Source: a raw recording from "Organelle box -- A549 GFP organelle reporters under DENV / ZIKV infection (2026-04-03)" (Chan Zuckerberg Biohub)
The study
Live A549 human lung adenocarcinoma cells, each well carrying one GFP-tagged organelle marker, were imaged in 3D every 6 h on a spinning-disk confocal, uninfected (two wells) or infected with dengue or Zika virus.

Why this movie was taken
It is one of 9 Zika fields (well D6) filmed with this marker, part of a systematic collection for comparing organelles across conditions; nobody chose it for what it shows. Left: GFP-tagged MAP1LC3B, a marker for autophagosomes, as a maximum projection that may not span the cells' whole depth, gamma 0.7, fixed contrast; the brightest parts can saturate. Right: label-free phase of the same field, one plane. 0.352 µm per pixel. Four frames at 0, 6, 12 and 18 h after the first frame; filming began a few hours after virus was added, exact delay and dose not given. No channel reports which cells are infected. Cells can move, divide or detach unseen between frames. There is no correction for bleaching, drift or focus. Fields of one well may overlap and are not independent replicates.

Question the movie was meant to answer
Do the distribution and brightness of GFP-MAP1LC3B, and the shape and number of the cells, change over 18 h in a Zika-virus-exposed well, and if so how?

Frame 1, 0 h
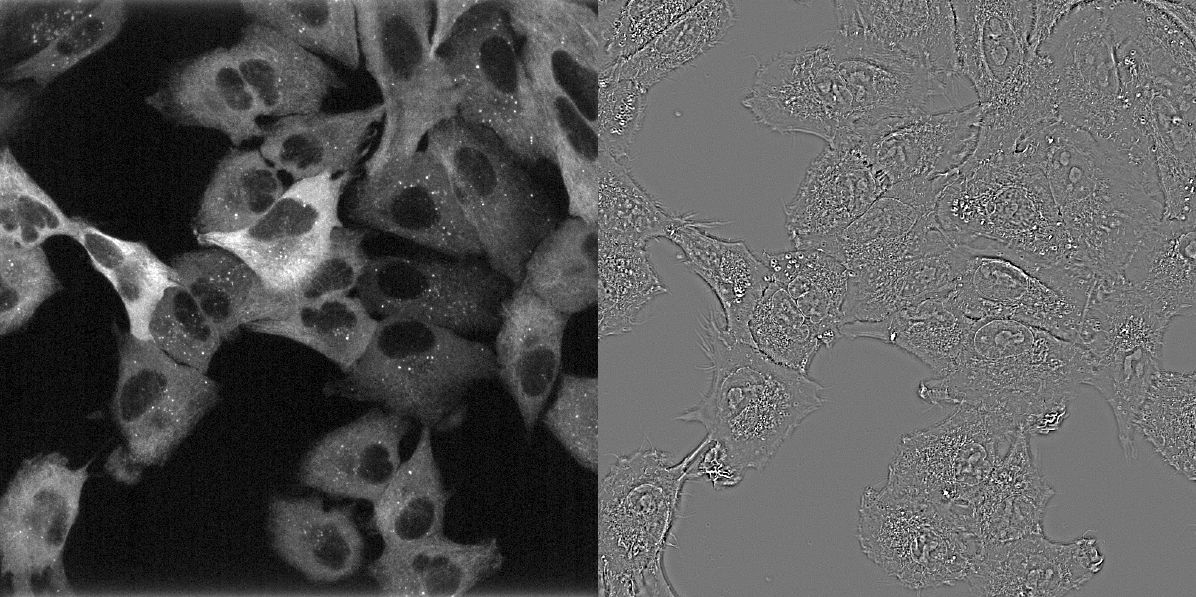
These A549 lung epithelial cells carry GFP-MAP1LC3B, which reports how they divide LC3 between a soluble pool and autophagic membranes. Normally cytosolic LC3 is lipidated onto growing autophagosomes, which enclose cytoplasm and fuse with lysosomes, where acid quenches GFP and proteases degrade it. Puncta therefore reflect formation minus clearance, not flux. Zika replicates on remodelled ER; it has been reported to induce autophagy in endothelial cells (PMC5977252), and its protease to cleave the ER-phagy receptor FAM134B (PMC6971992). The experiment asks whether exposure shifts this balance or damages the cells.

A few hours after virus addition, most LC3 is still soluble: it fills the cytoplasm diffusely and is lower in the nuclei. Most cells hold several to a few dozen small puncta, often beside the nucleus, probably autophagosomes from basal turnover, although a still image cannot exclude early induction. Two neighbouring cells hold much more diffuse GFP than the rest without being obviously richer in puncta, which probably reflects variable reporter expression. The cells are flat and attached, in patches separated by bare substrate, with granular cytoplasm in phase and no widespread rounding. Several nuclei are deeply lobed or appear multiple. Uninfected wells of the same series contain such nuclei and a similar density of puncta at this time, so neither points to Zika.

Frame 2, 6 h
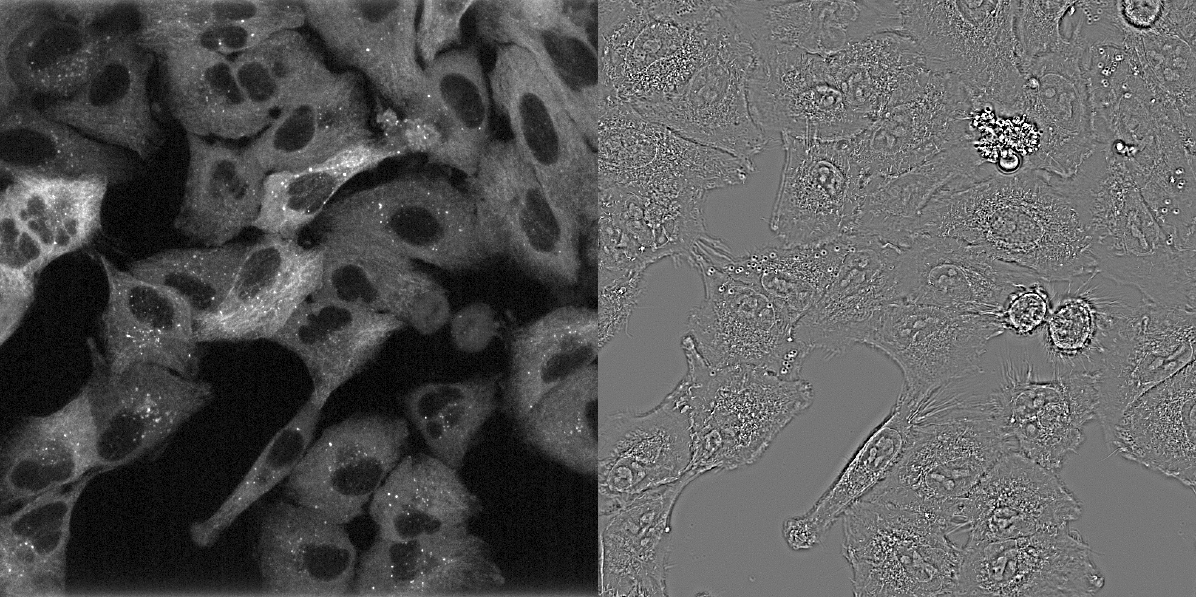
Some cells now hold more LC3 on membranes: two neighbours at the patch edge each carry a dense cluster of bright puncta beside the nucleus, where 0 h cells in this area had scattered spots. The cluster probably forms as autophagosomes move along microtubules toward the centrosome, where lysosomes gather. More formation or slower clearance would both fit, and most other cells remain largely diffuse, so this is not a field-wide switch. In the brightest cells the non-punctate LC3 looks fibrous, perhaps from LC3 binding microtubules.

The cells have also moved and reshaped, one stretching into a long spindle, so matching individuals across 6 h is uncertain. One cell has broken into a cluster of blebs, consistent with apoptosis. An adjacent pair is rounded and bristles with retraction fibres; they could be recent daughters or detaching cells. Most cells remain spread, and without infection status none of this can be pinned on Zika.

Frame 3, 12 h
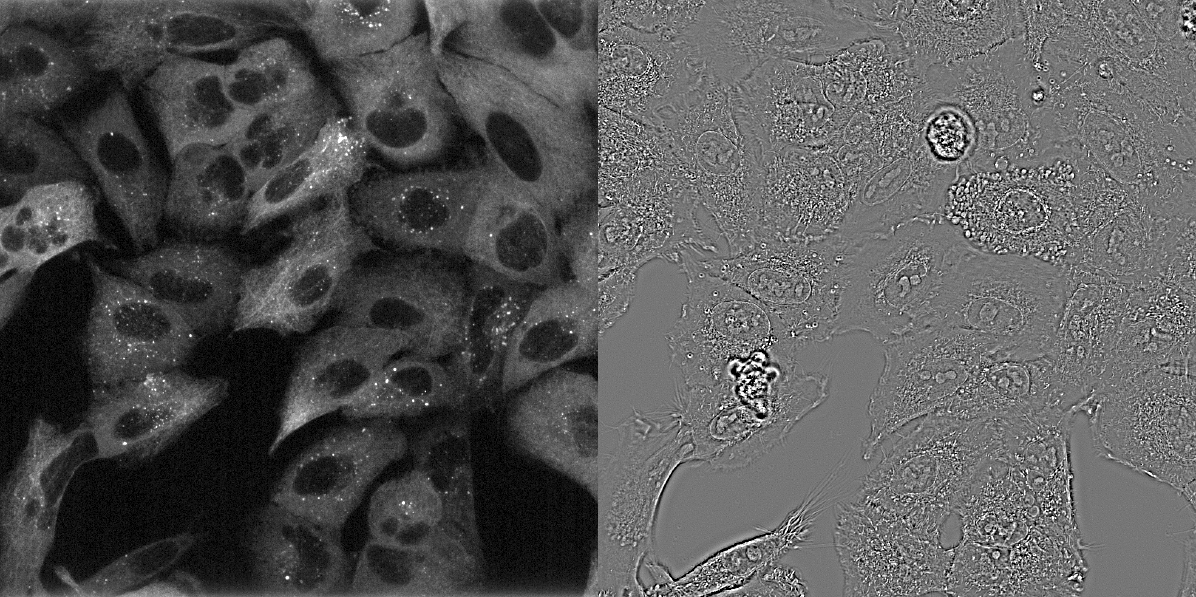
LC3 puncta are regrouping in individual cells without becoming denser across the field, and diffuse LC3 still dominates. One of the two edge cells that had a tight juxtanuclear cluster at 6 h now has its puncta scattered over and around the nucleus, so that gathering was probably temporary. Another cell now rings its nucleus with about as many puncta as it had at 0 h, drawn in closer, and its margin is crowded with vesicles or blebs in phase, suggesting stress or edge retraction. A nearby cell has little diffuse LC3 but many puncta, consistent with lipidation onto autophagosomes, though low expression or slow lysosomal clearance would also fit. The response is not uniform: what is probably the same bright, fibrous cell has fewer than half the bright puncta it had at 6 h.

Two of the brightest clusters coincide with a rounded body and a new knot of blebs in phase, so they may be GFP in dying-cell debris, or LC3 recruited around engulfed debris, rather than ordinary autophagosomes.

Spread cells now occupy the rounded pair's site, so re-spread daughters are plausible, but detachment followed by neighbours moving in is not excluded. Death remains scattered and most cells stay attached; Zika's role is unresolved.

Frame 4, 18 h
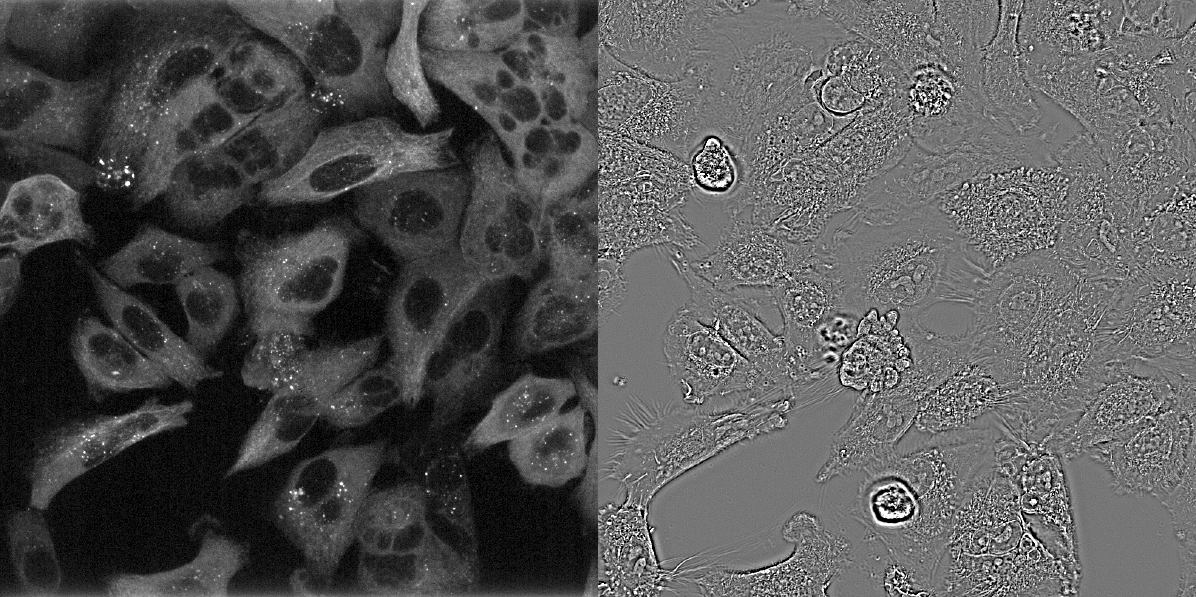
LC3 remains mostly diffuse at 18 h, and puncta are no denser across the field, so there is still no shared autophagic response. The densest puncta go with dying cells: two of the tightest clusters lie squarely over rounded bodies in phase, finer puncta overlie a large new knot of blebs at the patch edge, and a fourth cluster only partly overlaps a rounded body and may belong to the spread cell beneath. They are probably GFP aggregates or LC3 compartments in condensed cells, or LC3 on engulfed debris in attached neighbours. The elongated bright cell has lost its terminal cluster, while a rounded body carrying such a cluster now lies about 15 µm away; if it is the same body, the LC3 moved with it rather than staying in the cell.

The cell with the crowded margin at 12 h remains attached and still studded with granules or blebs to its edge, but it has lost most of its bright puncta, so its stress has not visibly resolved. Smaller, narrower cells with gaps between them now occupy the left patch; division, migration or retraction could explain this. One large cell contains many LC3-poor compartments where ordinary oval nuclei lay at 12 h. They exclude LC3 about as strongly as a neighbour's nucleus, which favours lobed or fragmented nuclei over vacuoles, although the cell may have migrated in.

Rounded or blebbed bodies have risen to about four, from two clear ones at 12 h, but most cells stay attached. The patch has stopped spreading, covering slightly less of the field than at 12 h, whereas uninfected fields of the same series kept filling in. That fits a Zika effect on growth or survival, but infection status is unknown and wells can differ.

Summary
LC3 moves between a soluble pool and autophagic membranes, and its puncta show the balance between autophagosome formation and lysosomal clearance. At 0 h these A549 cells kept most LC3 soluble, with scattered, often perinuclear puncta probably reflecting basal turnover. By 6 h, two neighbouring cells at a patch edge held dense juxtanuclear clusters, one cell had broken into blebs, and two had rounded up. At 12 h one of those clusters had scattered, and puncta were conspicuous in a few cells, including one with little diffuse LC3. Some of the brightest clusters, however, overlay a rounded body and a knot of blebs, so they may belong to dying cells or engulfed debris. At 18 h, diffuse LC3 still dominated, and several of the tightest clusters again matched such bodies. Meanwhile the cells migrated, elongated and regrouped; most stayed attached, but the patch stopped spreading after 6 to 12 h. The system thus showed uneven LC3 redistribution and accumulating death, without a shared autophagic switch.

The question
The movie answers this partly. LC3 distribution changes in individual cells, but puncta density across the field stays level or falls slightly (about 11 to 9 per 1,000 µm² of cell) and is within the range of three uninfected fields. Typical cytoplasmic GFP falls by about a fifth; uninfected fields ranged from a slight rise to a 16% fall, so bleaching or turnover could explain most of it. The two very bright cells at 0 h are less prominent later, through dimming, dilution or movement out of view. Cell shape changes clearly, with spindles, narrower cells and rounded or blebbed bodies; the bodies rise from none at 0 h to about four at 18 h. Cell number shows no obvious collapse, but migration prevents a reliable count. Cells covered about 58% of the field at 0 h, 67% at 6 and 12 h, and 63% at 18 h, and a second Zika field behaved similarly, whereas uninfected fields rose from about 43–52% to 73–86%. This suggests that exposure limits growth or survival rather than switching on LC3 puncta, but there is one Zika well and no infection marker. Zika-induced apoptosis in A549 is usually reported around 48 h (PMC8835863), so deaths this early need a direct test.

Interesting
1. Dying bodies coincide with intense LC3 puncta at 12 and 18 h. The rounded pair at 6 h stayed diffuse, as dividing cells do in the uninfected wells, so it may have been mitotic and rounding alone does not create puncta. Neighbours may recruit LC3 to engulfed corpses, or dying cells may concentrate GFP. The overlap is clear but its cause uncertain. 3D stacks, membrane and caspase markers, and lipidation-deficient LC3 (G120A) would separate these.

2. Several cells contain many LC3-poor compartments, most strikingly one large cell at 18 h. Zika induces ER-derived vacuoles in other cells (PMC6971992), but these compartments exclude LC3 about as strongly as a neighbour's nucleus, and lobed nuclei also occur in uninfected wells, so lobed or multiple nuclei after failed division are more likely. DNA, lamin and ER labels with viral-antigen staining would test this.

3. One cell's margin filled with vesicles or blebs at 12 h, and what is probably the same cell was still attached and studded at 18 h, with most of its bright LC3 puncta gone. It survived at least 6 h without visible recovery. Cells with beaded margins also occur in uninfected wells, so this need not be viral. Minute-scale imaging with membrane and caspase reporters would test whether such cells recover or die.

